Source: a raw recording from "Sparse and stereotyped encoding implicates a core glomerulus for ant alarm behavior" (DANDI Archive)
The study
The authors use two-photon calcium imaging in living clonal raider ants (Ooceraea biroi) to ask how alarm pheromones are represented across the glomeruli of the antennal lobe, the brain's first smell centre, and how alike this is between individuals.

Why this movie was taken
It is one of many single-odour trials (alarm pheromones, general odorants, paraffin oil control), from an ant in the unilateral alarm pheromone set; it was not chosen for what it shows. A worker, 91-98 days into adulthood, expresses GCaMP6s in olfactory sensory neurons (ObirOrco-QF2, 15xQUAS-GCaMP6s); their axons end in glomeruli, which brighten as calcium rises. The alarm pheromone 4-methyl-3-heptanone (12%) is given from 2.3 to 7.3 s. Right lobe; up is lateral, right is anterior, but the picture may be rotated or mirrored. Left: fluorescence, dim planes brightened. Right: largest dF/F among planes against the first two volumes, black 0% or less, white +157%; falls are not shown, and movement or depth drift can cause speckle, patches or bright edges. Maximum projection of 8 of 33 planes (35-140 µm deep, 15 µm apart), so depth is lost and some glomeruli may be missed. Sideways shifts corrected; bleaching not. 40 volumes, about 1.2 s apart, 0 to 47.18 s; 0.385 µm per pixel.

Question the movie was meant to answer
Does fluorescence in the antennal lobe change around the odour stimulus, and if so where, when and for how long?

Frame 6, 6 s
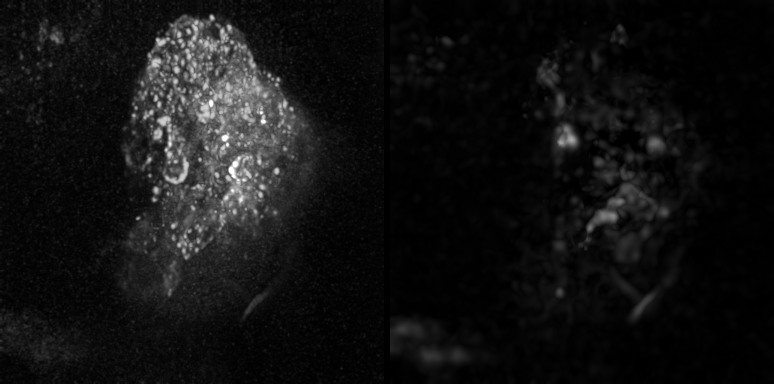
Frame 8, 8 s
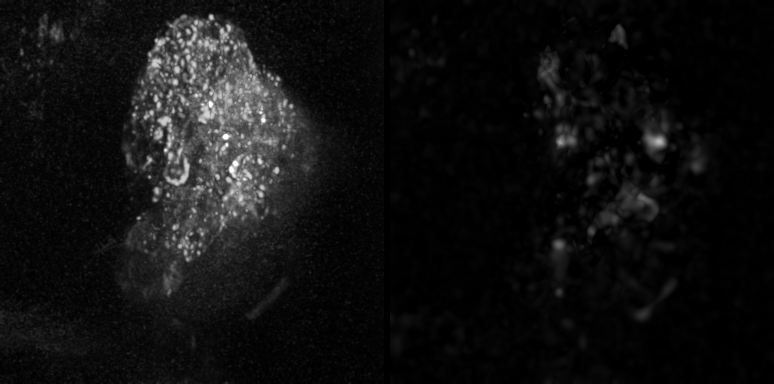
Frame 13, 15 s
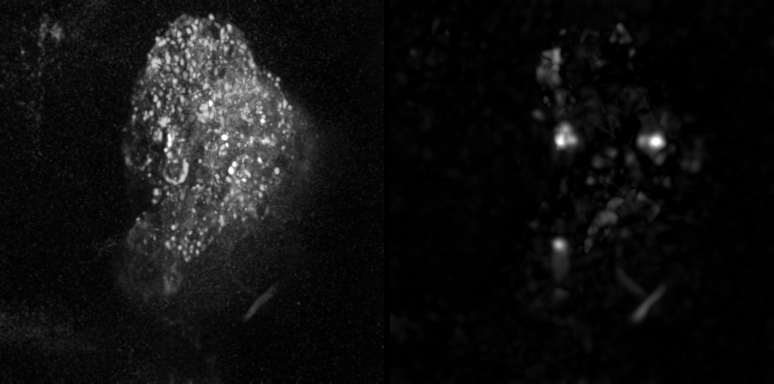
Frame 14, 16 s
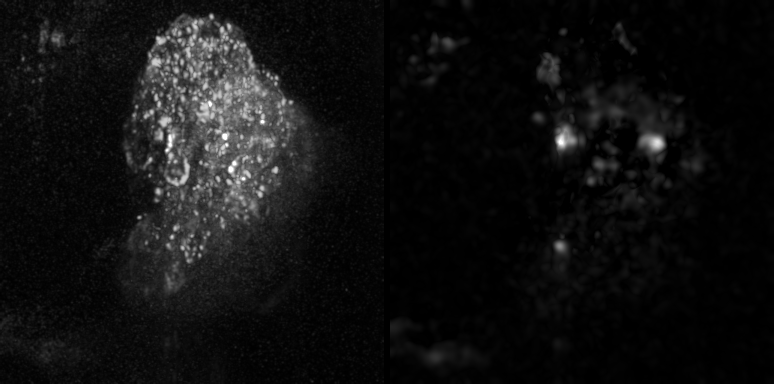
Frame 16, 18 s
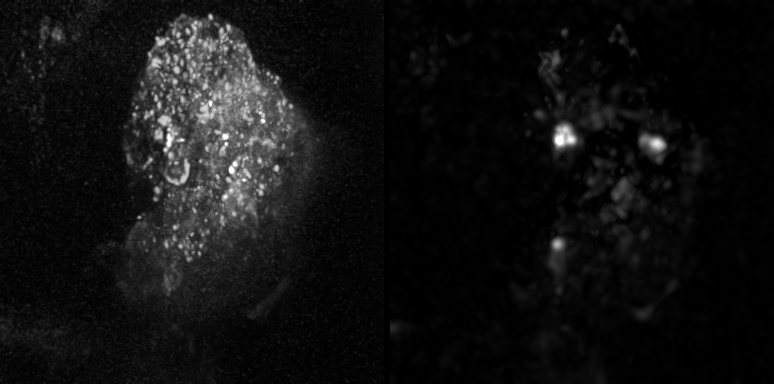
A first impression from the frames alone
Anterior input keeps rising after odour offset and then decays over tens of seconds. Frames: the patch emerges at 6 s, is greatest at 12-15 s (delivery ended at 7.3 s), and falls slowly with one brief dip at 33 s to under a third at 47 s. Established: GCaMP6s decay alone is too quick for this, and in fly sensory axons a 5 s odour adds store-dependent calcium. Inference: lingering odour, slow receptor unbinding, continued firing or store release keeps the input on. A lasting alarm signal at the first synapse could extend arousal beyond the plume. Slow depth drift could shape part of the decay, but the patch held its place through many shifts, and a patch recurred there in a second trial.

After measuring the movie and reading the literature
Smell-centre patch stays bright after alarm odour ends
In one ant's first smell centre, a small spot brightened during a five-second puff of alarm scent, peaked about five to seven seconds after the puff's nominal end and faded over about half a minute, in both of two trials; why it lasts is untested, and lingering scent was not ruled out.

The cause of this slow signal could not be tested: no odour trace, spikes, drugs, paraffin trial or separate planes are available. What follows is what is seen, in one ant.

A patch on the anterior side of the lobe is silent before the odour, appears at about 5-6 s, reaches about 130% dF/F at 12-14.5 s and fades to 29% of its peak at 47 s, time constant 34-40 s depending on the fit window. The fluorescence panel shows the same rise and fall, while surrounding tissue keeps its brightness and stays equally recognisable from 5 s on. A projection of 8 of 33 planes could have mixed sources: the left lobe is slower than the right. Drift is unlikely to make the whole time course but could alter its shape.

It repeats in 2 of 2 ketone trials of this ant, imperfectly. The second patch is displaced by several pixels, already reads 28% at 2.4 s, peaks at 75-83% and decays at 31-34 s; it ranks second of 62 maxima in likeness, in a trial where most bright maxima rise late through drift or other causes. The site is silent to the related hexanol, in a trial that registers weakly. Sustained peaks after nominal offset occur somewhere in four of five other movies, so slowness is common here rather than special to this patch.

"Input keeps rising after offset" is doubtful. The record says the odour was triggered at 3 s, and strong responders start at 5-7 s, so odour probably also leaves late. The slow fall is longer than GCaMP6s alone gives (established knowledge), so odour, firing or calcium persists, but which is unknown. Decay differs between sites (12-14 s at the weak anterior edge in the same trial), which speaks against one shared odour trace but also fits receptors of different affinity. Not all calcium here follows the odour: a posterior patch climbs until 33-36 s and is absent in the repeat. A lasting alarm signal at the first synapse is untested.

The source paper could not be opened. The nearest paper opened, PMC11265976, uses frames 9-14 as the peak and sums frames 6-40, and reports slow decline only for 3-hexanone in one glomerulus. Fly axons show a delayed store-dependent component after 5 s odours and prolonged responses in some glomeruli. What remains new is one decay time at one site in one ant. Verdict: real, a new case of a known kind, low interest.

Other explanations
(1) Prolonged endogenous signal: store release, slow receptor unbinding or continued firing (about 20%). For: in fly receptor axons a 5 s odour adds a delayed store-dependent part (PMC3226658); site-to-site decay differs here. Against: nothing here separates it from lingering odour.
(2) Depth drift, movement or projection (about 10%). For: similarity dips to 0.76 at frame 5, as the patch begins; only 8 of 33 planes are shown and the largest plane value is taken; late-peaking speckle is common (9 of 20 maxima here, 31 of 47 in the repeat); the repeat is displaced. Against: fixed place, flat ring brightness and similarity, residuals unrelated to similarity, similar tau in a trial with different drift.
(3) Spontaneous calcium that coincides with the odour (about 10%). For: the posterior patch in this movie falls to 22-27% at 12.1 s, rises to about 130-140% at 33-36 s and is absent in the repeat (10% or less); a spot in rec_15995565 jumps from 41% to 112% at 15.7 s. Against: onset within delivery and similar tau in 2 of 2 trials; only two trials.
(4) Two sources blended: not an alternative to the signal, but it could stretch tau; the two lobes differ and it is not excluded.

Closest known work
Nearest opened: PMC11265976, same species, laboratory, sensor and 5 s odours; measures alarm-glomerulus responses over the full 40 volumes and notes slower decline to 3-hexanone in PGb. What is left as new: only a number, a decay of about 34 s at one unidentified site in one ant at 12% ketone.
PMC3226658 (opened in part): fly receptor axons, 5 s odour, delayed store-dependent component, tested there by block and RNAi; not tested here.
PMC5960692 (opened in part): fly ORN axons, prolonged responses in some glomeruli, most back to baseline within 20 s, odour pulse checked by photoionisation detector.
PMC2841603 (opened in part): Camponotus projection neurons, 1 s odour, some peaks just after offset, return over several seconds.
PMC6581506 (abstract only): sustained ORN axon calcium in flies. PMC10334690: could not be opened.

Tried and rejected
Central crescent as a fast control: rejected, it peaks at frames 5 and 7, when the tissue moves. The 33 s dip: within the scatter. Residuals against focus similarity: no relation, r = 0.11. Hexanol hot spot as the same glomerulus: undecided, 35 px away with weak registration. Anterior-edge patch as proof against lingering odour: rejected, weak and inconsistent between trials. Claim that the repeat is exact: narrowed after a check (displaced, early 28%, only 2nd of 62 in likeness). Searches for long-lasting alarm or pheromone responses after offset gave no closer ant case. A check gave no output and is not used.

